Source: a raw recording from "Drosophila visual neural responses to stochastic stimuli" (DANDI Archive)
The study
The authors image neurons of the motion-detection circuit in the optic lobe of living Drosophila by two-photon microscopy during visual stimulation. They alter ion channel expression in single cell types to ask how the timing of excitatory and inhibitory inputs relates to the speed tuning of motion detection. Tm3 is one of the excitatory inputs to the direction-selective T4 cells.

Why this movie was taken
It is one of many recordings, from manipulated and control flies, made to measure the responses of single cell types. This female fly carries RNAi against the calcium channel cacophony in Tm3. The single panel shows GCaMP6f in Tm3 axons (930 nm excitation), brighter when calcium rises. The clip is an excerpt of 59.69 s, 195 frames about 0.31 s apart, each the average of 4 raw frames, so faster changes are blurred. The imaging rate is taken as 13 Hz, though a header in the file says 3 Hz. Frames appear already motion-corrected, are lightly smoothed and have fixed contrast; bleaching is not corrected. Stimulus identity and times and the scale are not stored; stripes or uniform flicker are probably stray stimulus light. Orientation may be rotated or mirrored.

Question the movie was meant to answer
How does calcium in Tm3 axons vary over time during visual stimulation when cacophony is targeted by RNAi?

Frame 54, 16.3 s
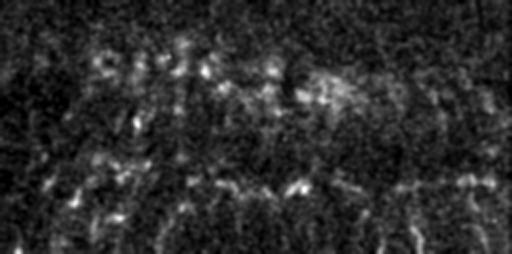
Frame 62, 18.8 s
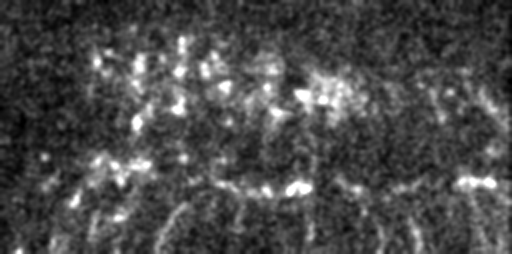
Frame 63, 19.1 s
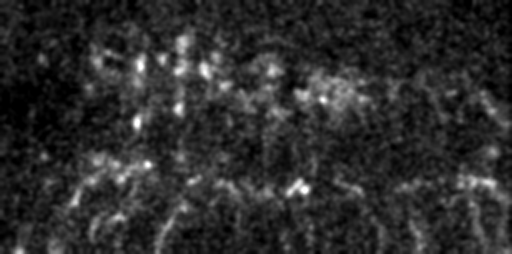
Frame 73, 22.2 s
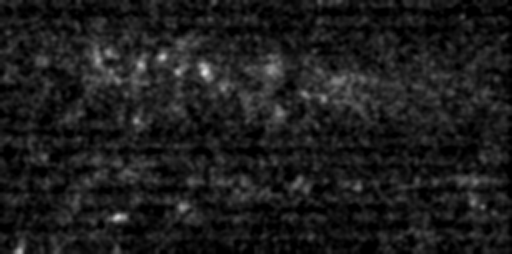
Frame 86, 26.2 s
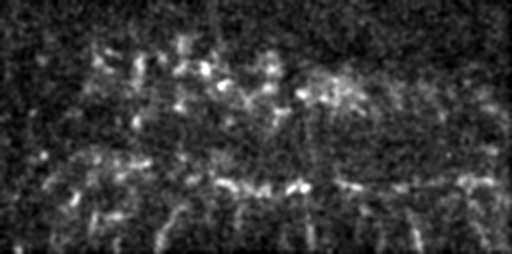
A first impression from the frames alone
One Tm3 arbor runs against the cycle and seems to build up late in each rest. Frames: this arbor is among the brightest first-band structures late in rests (5.5, 13.5-15.1, 23.7, 33.8, 44.3 and 52.6 s), when nearly all other arbors are low. It looks weaker or softer early in some rests (3.4, 11.7, 22.2 s) and in many active frames (16.9, 27.1, 47.7 s). The earlier measurement put it about 15% dimmer in all five complete spells than in the following rests. The late-rest build-up is a further visual impression and has not been measured. Inference: a column outside the stimulated area would simply be flat, so an inverted response suggests surround inhibition during drive with slow release afterwards, an OFF-like or contaminating cell in the driver line, or a stimulus-locked focal shift. Knowledge: medulla columnar cells can have antagonistic surrounds, so a stimulus edge could produce inversion. The arbor is fairly bright at 18.8 and 37.5 s, when background is also high, so the inversion is partial.

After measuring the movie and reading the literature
Slight dimming at the edge of responding neurons
In a fly's visual system, one or two nerve endings at the edge of the responding area look slightly dimmer when their neighbours light up, but the effect is small, did not survive an unselected test and could be a focus shift; the claimed slow build-up in each pause was not established.

Two results come first because they go against the finding. When every bright spot in the movie was tested without choosing any, none of 83 was significantly inverted; the arbor in question was lower in five of six cycles, p=0.099. And that arbor looks wider in all six spells, as a small focus change would make it. The tests that would settle the cause, a red structural channel and receptive-field mapping, cannot be run on these data.

What is seen: most Tm3 arbors brighten about every 10 s; 73 of 83 spots do so in every cycle. The arbor the reader chose, with a nearby arbor-free patch subtracted, is lower in spells in six of six cycles, on average 14% below the following rest, in one spell only 3%. Without subtraction it is lower in five of six. A spot further out behaves alike, but the lower part of the arbor and another outer spot do not change. So the inversion is small, local and consistent in a chosen region, not proved beyond selection.

The late-rest build-up is not established. Five of six rests rose and one fell by as much as the largest rise (p=0.34; permutation p=0.057). Even a 50% ramp would be missed a third of the time, so it is not excluded.

Of five other movies, one RNAi fly has 4 of 58 inverted spots, all away from its driven zone. The fully driven fly, another RNAi fly and the control have none; one movie has almost no cycle. In the positive fly the inverted arbors fire bursts during rests, and their time course does not match this movie's.

The leading explanation, inferred at about 45%, is that these columns look outside the stimulated area and get only surround suppression. Focus change (25%) and OFF-like or other labelled cells (17%) remain open.

Could handling of the data have produced it? The frames are one plane, motion-corrected, averaged by four and smoothed. Lateral correction is not the cause, but a stimulus-locked change of depth could survive all of these steps. Averaging blurs fast events and could hide bursts behind an apparent ramp. The clip holds only six cycles, the last cut short, chosen without stimulus times.

The idea is known: inverted Tm9 responses were put down to receptive fields off the screen, and Tm3 is suppressed by surround contrast. The source paper could not be opened.

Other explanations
1. Stimulus-locked axial focus shift or local blur, 25%. For: the arbor is wider and dimmer in 6 of 6 spells and the spot 12 px away also widens; no structural channel. Against: the outer spot dims without consistent widening and (162,58) keeps its width; lateral shift between states is at most 0.3 px. A rise in surrounding haze could also widen the spot. 
2. OFF-like response or another labelled cell type, 17%. For: arbors in rec_15982238 burst during rests. Against: none among driven arbors and none in the fully driven fly. No anatomy was tested. 
3. Fly movement or state, 5%. Not testable. 
4. Background or processing artefact, 3%. Background rises in spells, so over-subtraction could create a dip; but with no subtraction the dip remains in 5 of 6 cycles. 
5. Chance plus selection, 5%. The ROI was picked for this behaviour; the unselected p is 0.099. For the ramp, chance is the leading reading.

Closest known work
Nearest: PMC8371135 (opened). Its Fig. 7f caption says a few Tm9 cells show a calcium decrease to an OFF flash, likely because their receptive fields lie outside the screen; it cites Fisher et al. 2015 (not opened). Same: sign-inverted calcium in a minority of columnar cells and the same explanation. Differs: Tm9, OFF pathway, flashes, no cacophony RNAi. 
PMC10256145 (opened): in Tm3 axon terminals a moving-grating surround cuts the centre response to 24% and stochastic noise to 48% of that with a static surround. Differs: suppression of a driven response, not a drop below rest. 
PMC8891015 (opened): Tm3 voltage receptive fields, keeping only cells far enough from the screen border to cover the surround. Differs: voltage; no inverted calcium response in the passages read. 
PMC13211874 (opened): cites earlier work for inhibitory centre-surround organisation in lamina and medulla and suggests C2 as a source. Differs: no Tm3 edge inversion in the passages read. 
Left as new: only a possible example in cacophony-RNAi Tm3 axons, in 2 of 6 movies, one of them weak.

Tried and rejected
Unselected spot test in five movies: inverted spots 0/83 main, 0/67, 0/62, 0/72 control, 4/58 rec_15982238. Width test: came out partly for a focus change. Ramp tests and power: not established. Background choices, lateral-shift regression, larger ROI (0.78-1.01). Frame-wise correlation of the core with the drive is only -0.14, and -0.11 after shift regression. Matching the traces of the two flies with the same raw-frame range: -0.05 to 0.28, so no shared time course. Patches at 0.77-0.80 of rest in the control were chosen after the fact and did not hold in the unselected test; frames there move 2.5-5.8 px s.d.. My first filing called the inversion real and used the spot 12 px away as a control; checks weakened both.

